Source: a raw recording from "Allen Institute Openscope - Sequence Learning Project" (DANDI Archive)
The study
Head-fixed mice on a running wheel passively watch three 2 s greyscale natural movie clips (A, B, C) while multi-plane two-photon imaging records four visual cortical areas at two depths each. Random-order sessions come before and after training with the fixed sequence A-B-C. The study asks whether cortical neurons come to predict a learned sequence, and whether this is common to several areas.

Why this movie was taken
It is one of many recordings, not chosen for what it shows, and may be uneventful. Training session, repeats 273-283 of 500, 27 min in, with two earlier training sessions on record. Awake male mouse 690567, 145 days old, Cux2-CreERT2;Camk2a-tTA;Ai93(TITL-GCaMP6f); primary visual cortex (V1), 267 µm deep. GCaMP6f in upper-layer excitatory neurons brightens when a cell fires. Left: fluorescence, fixed contrast. Right: same field as dF/F against each pixel's median in this clip, 0% (black) to +26% (white); flickering speckle is noise. Pixels 1.21 µm; 142 frames over 59.32 s, about 0.42 s apart, each averaging 4 raw frames; motion-corrected by the authors, smoothed. Clips run back to back: B from -1.2 s, C 0.8, A 2.8, B 4.8, then C-A-B every 2 s. Recorded running speed is 0 cm/s throughout.

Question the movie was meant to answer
Which parts of the field, if any, change in fluorescence, when, and does any change relate to the clip being shown?

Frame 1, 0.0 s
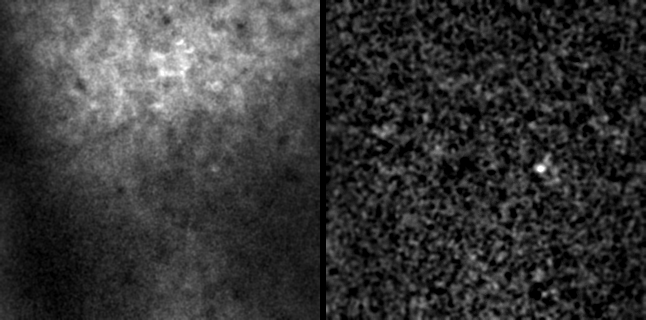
This is a patch of upper-layer V1 in an awake, stationary mouse. Excitatory pyramidal neurons here receive visual input relayed through thalamus and layer 4, along with recurrent and feedback signals from other cortical areas. When a neuron spikes, calcium enters through voltage-gated channels and binds GCaMP6f, which brightens within tens to hundreds of milliseconds and fades over several hundred more, so each transient reports recent firing rather than single spikes. The experiment asks whether repeating A-B-C teaches these cells to anticipate the next clip, or whether they simply respond to the current one.

The network looks sparsely active now, about 1.2 s into clip B. One compact source stands well above its own median in dF/F, with a small matching bright spot in the fluorescence; it is probably an active cell body, though a bright dendrite is possible. Fainter signal beside it could be its processes or noise. The rest of the field shows no clear activity. The diffuse glow is mostly neuropil, the tangled axons and dendrites, and the small dark gaps are probably vessels or unlabelled or dim cell bodies. The darker flank probably reflects overlying vessels or weaker collection, not silent neurons. One frame cannot tie this cell to clip B; that needs repeats.

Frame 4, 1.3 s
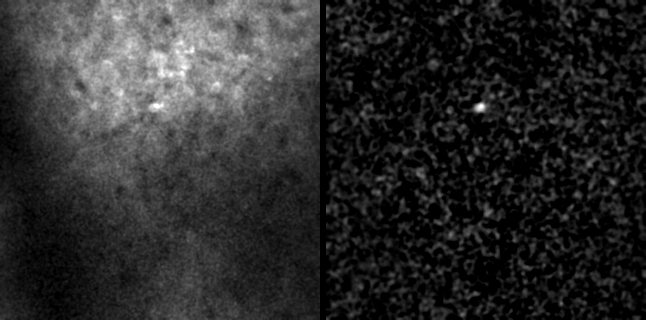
Activity passes from one neuron to another, as expected for a sparse code in which different upper-layer cells respond to different moments of a scene. The first source is nearly back to baseline by 0.4 s and indistinguishable from noise by 0.8 s, consistent with a brief burst followed by calcium clearance and GCaMP6f decay.

A second compact source, at the edge of the brighter neuropil, is already strong at 0.4 s, late in clip B. It drops almost to baseline around the switch to C, then rises again by 1.3 s, about 0.5 s into C. This suggests two bursts, possibly driven by separate image features. Spontaneous firing or slight tissue movement in depth could also contribute, and one pass cannot show clip preference or prediction.

The field-wide dF/F level also falls by 0.8 s, then partly recovers. Shared neuropil input is possible, but small depth or brightness changes could do the same.

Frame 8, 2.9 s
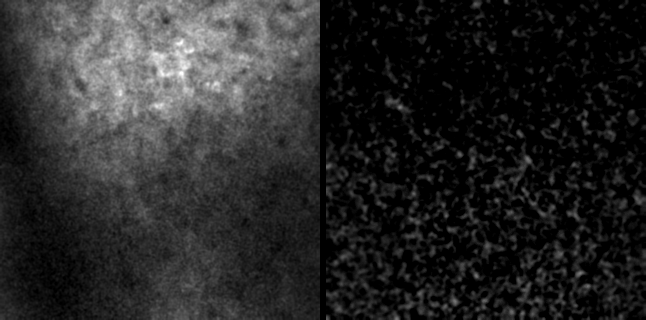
Midway through clip C, several neurons fire close together and the patch then quiets. By 1.7 s the second source, already rising, brightens strongly, and two more compact sources appear in the bright neuropil. One of these is almost gone by 2.1 s, whereas the second source and the other newcomer stay active. A fainter crescent joins the latter, probably a neighbouring cell or process, though a cytoplasmic ring around a GCaMP-poor nucleus is possible. By 2.5 s only traces remain, and by 2.9 s those have gone.

These different time courses favour separate spiking over a shared depth shift. Image features in C may drive them, but one pass cannot separate that from spontaneous co-activity.

Most of the field falls below its median at 2.5 s; by 2.9 s the dimmer half has recovered more than the bright neuropil. Reduced shared input or a slight depth change could explain this. Clip A is only about 0.1 s old, too early to judge a response.

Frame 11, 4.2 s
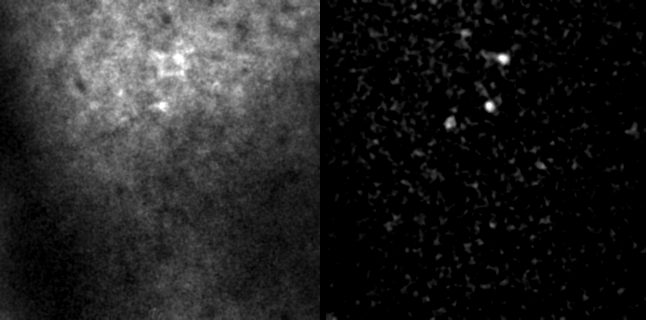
Late in clip A, a few neurons fire close together after a quiet spell, again a sparse response rather than a wave across the patch. No compact source stands out at 3.4 s. By 3.8 s, about 1.0 s into A, one cell at the lower border of the bright neuropil shows a faint rise. By 4.2 s it is strong, joined by a second strong source within the bright neuropil and a weaker one nearby. The two strong sources also brighten in the fluorescence, supporting calcium entry during spiking. The lower-border cell lies about 13 µm from the one that fired in C, so it is probably a neighbour rather than the same neuron. A shared image feature in A might drive the pair, but only repeats can test this.

The whole field dips at 3.4 s, recovers by 3.8 s and partly falls again while these cells brighten, so their rise is separate from it. The barely labelled flank dips too. A, B and C carry different images, so dips at different phases of different clips can still be locked to the stimulus. Screen light reaching the detector, shared neuropil input and depth shifts all stay open until the clips repeat.

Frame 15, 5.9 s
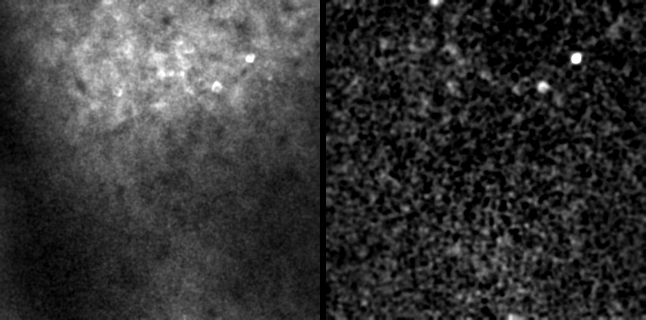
The late-A group falls silent and, about 1 s into clip B, different neurons take over. By 4.6 s only the upper of the two strong late-A sources keeps a trace, and by 5.0 s it is gone too, consistent with brief firing followed by calcium clearance. The wider field is no lower at 4.6 s than at 4.2 s, so the drop belongs to the cells.

No strong source appears in the bright neuropil until 5.9 s, when two light up there within one frame interval, fast enough for bursts of spikes. Both stand out in the fluorescence. One forms a small ring, as expected of a cell body whose nucleus excludes GCaMP6f. Brief sources at the field's margins are harder to trust, because motion correction is weakest there.

The wider field brightens at 5.5 s, before this pair, by about the same absolute amount in the bright neuropil, the dim half and the barely labelled flank. Fluorescence from neuropil input or a depth shift should rise most where GCaMP is dense, so added light, probably from the screen, fits better; neuropil may still contribute. The field was similarly high at this phase of the first B, but one match does not establish a repeatable response by any neuron, let alone prediction.

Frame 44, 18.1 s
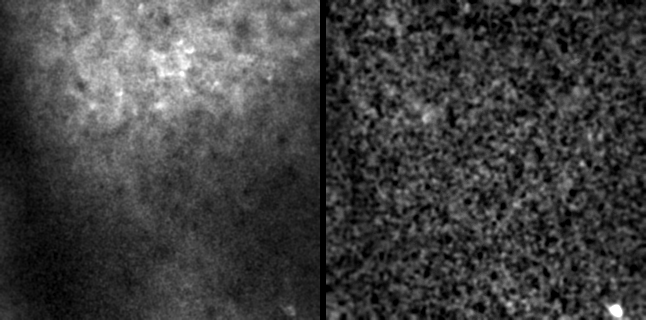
Repeats begin to show which neurons follow the clips. The brighter of the two cells that lit up together at 5.9 s, 1.1 s into B, fires again at the same spot from 11.8 to 12.6 s in the next B and fades through early C. It is silent 1.3 s into the third B (18.1 s), so any drive from B is unreliable, perhaps varying with eye position or cortical state. Its partner does not rejoin it; it fires more strongly 0.8 s into C (7.6 s), together with the lower-border cell that flared in the first C.

The other lower-border neuron, about 13 µm from that C-active cell, gives the clearer repeat. After 4.2 s it fires again at 10.1 and 16.0 s, 1.2-1.4 s into three As in a row, and stays silent in B and C. Neighbouring neurons may thus follow different clips. The second C pass lights three cells about 0.8 s in, the third C pass two different ones at 13.9 s, and a corner source appears at 18.1 s, visible in fluorescence but less certain at the margin.

The wider field is low in A and rises through B, and the rise reaches the barely labelled flank, so screen light probably adds to any shared neuropil input. Prediction remains untested.

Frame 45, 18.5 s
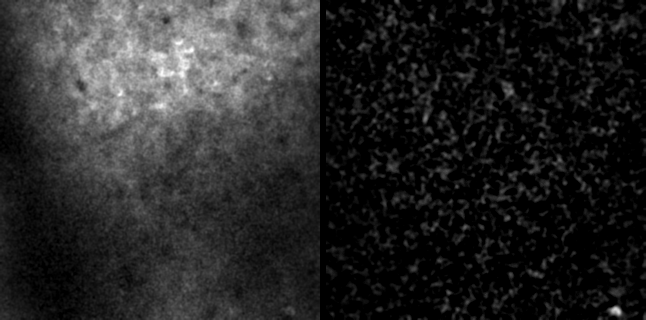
The patch quiets about 1.7 s into clip B, just before the expected switch to C. The corner source weakens in both dF/F and fluorescence but remains the strongest, as expected if firing has slowed or stopped and calcium is clearing while GCaMP6f decays. No strong source appears in the bright neuropil, so the neuron that fired in two earlier Bs stays silent late in this one, weakening the case for reliable drive. Two faint patches there are too weak to call firing.

Nearly the whole field falls in one frame interval, including its dim half and the barely labelled flank, while the contrast of fine structure hardly changes. That gives no sign of a depth shift. Loss of added light, such as screen light reaching the detector, fits the fall in the flank, and a drop in shared neuropil input could explain why the bright neuropil loses somewhat more. Each earlier B also ended with a fall, so the component follows the clip; falling on the image just shown needs no anticipation of C.

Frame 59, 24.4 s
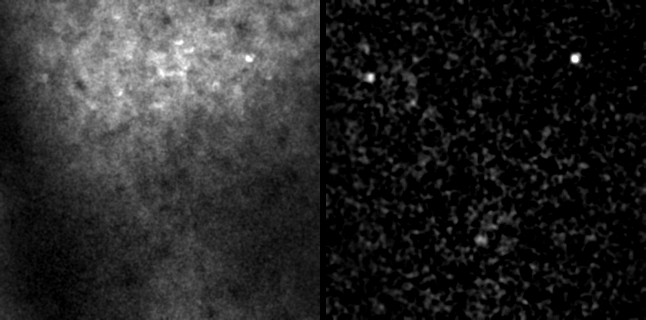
The patch keeps handing activity between small sets of neurons, and some of them are returning ones. The corner source is gone by 19.4 s, when two sources are active about 0.6 s into C; one persists as a source near the margin joins at 19.8-20.2 s, and all have faded by 20.6 s. About 1.5 s into A (22.3 s), the upper neuron of the first late-A pair lights up again at the same spot. The lower-border cell, which fired in the three earlier As, barely rises, so A does not always drive it.

By 23.6 s, 0.8 s into B, two others replace it, one of which also fired 0.9 s into the previous B. By 24.4 s they have faded and two more are strong. The one very clear in fluorescence lies exactly where the cell active in the Bs at 5.9 and 12 s was, so that neuron has now fired in three of four complete Bs, each time 1.0-1.6 s in. A recurring image feature would explain this better than chance firing.

The wider field falls sharply by 21.5 s, 0.7 s into A, brightens early in B and drops again late in B, at phases seen before. Screen light and shared synaptic input to the neuropil could both contribute; none of this shows prediction.

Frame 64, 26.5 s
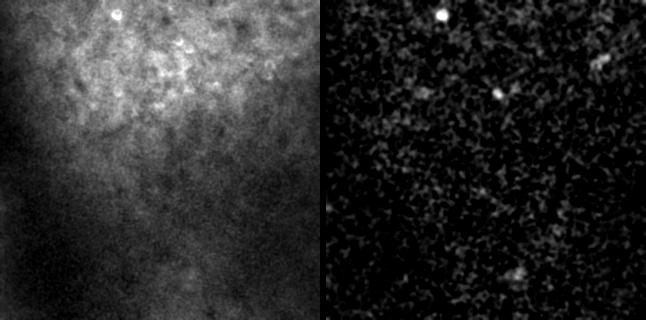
Clip C brings a brief quiet spell, then a burst of near-simultaneous firing. Both late-B cells are gone by the switch at 24.8 s, and only a neuron near the field margin is strong. By 25.7 s, 0.9 s into C, three sources flare together in the bright neuropil, one with a thin process that is probably its dendrite. One is gone by 26.1 s and the other two fade by 26.5 s. A weak neighbour then strengthens as the margin neuron fires again; its fluorescent ring supports a real cell body.

One of the trio also flared 0.9 s into the first C at the same spot, and the lower-border cell active in the first two Cs rises weakly beside it now. A shared image feature in C therefore probably contributes. The rest of the group is new, and the repeating member stayed quiet in the three Cs between, so who fires varies from pass to pass and chance co-activity still plays a part.

The neuropil brightens with the trio, but falls by 26.1 s while two cells stay bright, so a depth shift alone is unlikely to explain them. None of this separates response from prediction.

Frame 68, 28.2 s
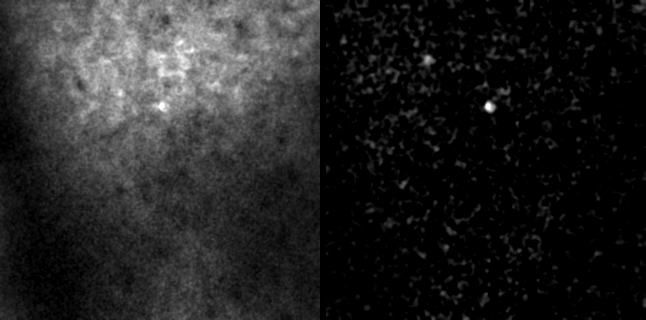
The patch quiets across the C-to-A switch, then one neuron fires late in A. The margin neuron and the other late-C sources are gone by 26.9 s, as expected once firing stops and calcium clears. No strong source appears until 28.2 s, 1.4 s into A, when a cell at the lower border of the bright neuropil brightens in both dF/F and fluorescence. It sits at the same spot as the cell that fired at 4.2, 10.1 and 16.0 s, 1.2-1.4 s into three earlier As, and about 13 µm from the lower-border cell seen in C. It has now fired in four of five As and in neither other clip, which makes an image feature late in A its likely drive; it was nearly silent in the A before this one. A second, weaker source also fired 1.2 s into the A at 16.0 s.

The wider field is lowest about 0.5-1.0 s into A, resembling earlier dips. At A onset the dim half again stays higher than the bright neuropil. Light leaking from the screen could do this, because it adds proportionally more where fluorescence is weak, so this dip need not be neuronal.

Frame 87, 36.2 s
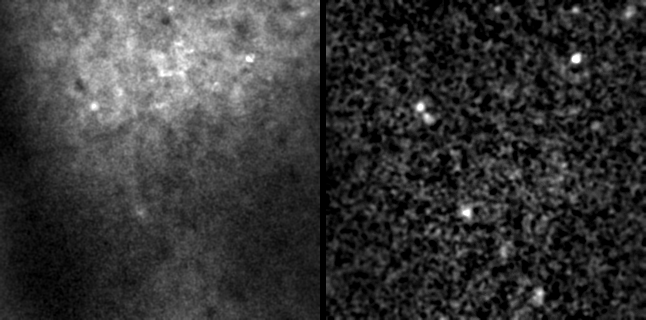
Two neurons now strengthen the case for B-related drive. The bright-neuropil cell that fired in three earlier Bs fires in both new ones, at 29.9 s and from 35.8 to 36.2 s, 1.0-1.5 s in; since 4.8 s only one B has passed without it. A lower-border source active at 30.3 and 36.2 s, about 1.5 s in, had also fired 1.5 s into an earlier B (6.3 s); it has a different partner beside it each time now. Image features could drive both, though skipped passes show the drive is not fixed. The current partner is not B-specific: it fired strongly late in A (34.1-34.5 s), left only a trace early in B, then fired again.

The late-A cell from 28.2 s returns only faintly 1.3 s into the next A, so its drive varies from pass to pass.

Late in C, several cells and the bright neuropil rise together, with little change in the dim half. Screen light should add proportionally more where fluorescence is weak, so shared synaptic input fits better, though depth shift remains possible. The field drops again in A and recovers through B, with the dim half leading at 35.3 s, where light leak remains plausible. Prediction remains untested.

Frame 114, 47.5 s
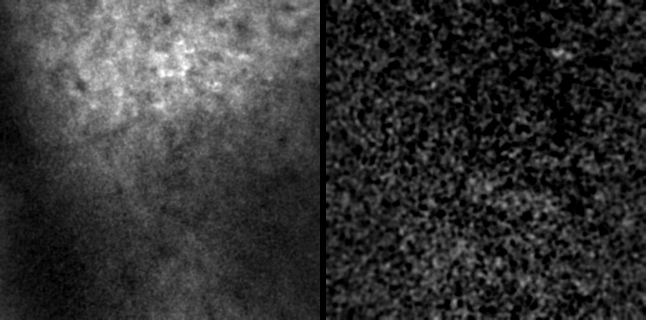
The bright-neuropil cell keeps following B but loses selectivity. It fires in this B at 42.1-42.5 s, yet its strongest event comes in C (37.4-39.1 s), and it fires again late in C (44.2-45.0 s) and late in A (46.3 s). A second cell about 9 µm away flares at 37.9 and 45.0 s, but the two can be seen side by side, so the change is not just a neighbour's light. Raised excitability is one guess. The largest rise of the interval is a different cell's, 0.9 s into B (41.7 s).

In C, three cells flare together about 1.0 s in (43.8 s). Two of them, including the lower-border C cell, flared together in the first C, and the third joined that cell in the second, so a shared image feature probably drives them. The previous C lit another set instead, two of which had each fired near this phase of an earlier C. The late-A lower-border neuron fires 1.1-1.5 s into A (45.9-46.3 s) and drops to a trace within 0.4 s, at its usual spot about 13 µm from the C cell; this is its fifth clear response in eight As.

Now, 0.7 s into B, only one faint source remains. The wider field was low through A and is recovering, most in its dim half, so screen-light leak remains plausible. Prediction remains untested.

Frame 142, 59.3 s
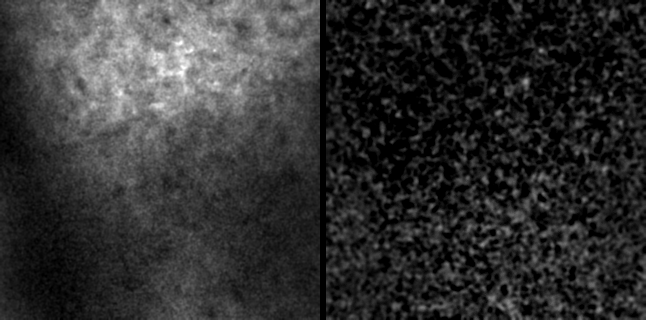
The patch again passes firing between small sets of neurons, and the last passes give clip drive more support. The late-A lower-border neuron fires 1.4 s into A (52.2 s) and very strongly 1.3 s into the next (58.1 s), drops sharply by 58.5 s and is gone by 59.3 s. That makes seven clear responses in ten As and none in B or C. Its neighbour, about 13 µm away, fires 0.8 and 0.7 s into both Cs (49.6 and 55.5 s), making six clear responses in ten Cs. The two probably follow different image features.

B recruits returning cells too. The bright-neuropil cell fires at 48.0 s and again at 53.9-54.3 s, 1.1-1.5 s in, joined by the cell that fired so strongly 0.9 s into the B at 41.7 s. It also fires late in C (50.5 s) and A (52.2 s), but not in the last C or A, so its loss of selectivity may be temporary. Several scattered cells are active 0.4 s into A (57.2 s).

The wider field is again lowest within A, drops just before the B-to-C switch and recovers early in B, mainly in its dim half, so screen-light leak remains plausible. These few fixed-order repeats support clip-related firing, but cannot separate it from prediction.

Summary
Upper-layer V1 pyramidal neurons take in feedforward, recurrent and feedback input. When they spike, calcium enters and GCaMP6f brightens, then fades over several hundred milliseconds. In this awake, stationary mouse, small and changing sets of cells fired briefly while most showed no clear signal, which fits a sparse code. In other work, V1 neurons answer natural movies with sparse, well-timed episodes whose strength varies (PMC8397750).

Three neurons recurred at fixed spots. A lower-border neuron fired 1.1-1.7 s into seven of ten As (near 4, 10, 16, 28, 46, 52 and 58 s). Its neighbour, about 13 µm away, fired 0.7-1.0 s into six of ten Cs (near 1.7, 7.6, 25.7, 43.8, 49.6 and 55.5 s). A bright-neuropil neuron fired 1.0-1.6 s into eight of nine complete Bs, missing the one near 18 s; from about 37 to 52 s it also fired in C and A. The whole field rose and fell separately from these bursts.

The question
Yes, in part. Compact sources, mostly in the bright neuropil, change within one or two frames, and some changes relate to the clip.

The most selective is the A neuron, with no clear response in B or C. The C neuron is almost as selective: it was silent in A, and its one strong event outside C came 1.6 s into the first B. The third neuron prefers B reliably but not exclusively. Groups about 1 s into C share members from pass to pass, which supports image drive, but their make-up varies.

The field-wide level also follows the clips. It rises about 0.5-1.5 s into B and is lowest in A, in bright, dim and barely labelled regions alike. The bright neuropil alone rises strongly about 0.5-1.5 s into C.

Fixed order cannot separate a visual response from prediction, nor can this clip show learning.

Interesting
1. The B-preferring neuron temporarily loses selectivity. Before 36 s its strong events fall in B, with some spill into C; then it fires in C (37-39, 44-45 and 50.5 s) and A (46.3 and 52.2 s), and in the last pass in B only. A second cell about 9 µm away is resolved from it, so overlap does not explain the change. Arousal, eye position or recurrent drive could raise excitability without running. Full-session traces and pupil records would test it.

2. Adjacent neurons prefer different clips, A and C. Mouse V1 mixes diverse tuning locally, though it is not strictly salt-and-pepper and similarity falls off over about 40 µm (PMC4974656). My confidence in the preference within this clip is fairly high, but not in its permanence. In a random-order recording of the matching field four days earlier, the A neuron's spot fired late in several Bs and not late in A. A different cell, a change between sessions or an effect of order could explain this; one minute of each cannot decide. Averaging all 500 repeats and tracking the cells across sessions would.

3. The field's rise in B has two parts. One is nearly equal everywhere, so screen light is my leading explanation; the other grows with fluorescence, as neuropil input would. The rise in C is mainly of the second kind. The B rise also appears in the random-order recording, so it does not need the learned sequence. Neuropil responses to gratings are known to be more reliable than those of nearby cells (PMC5519560). Recording with the laser off during the clips would isolate the screen light.

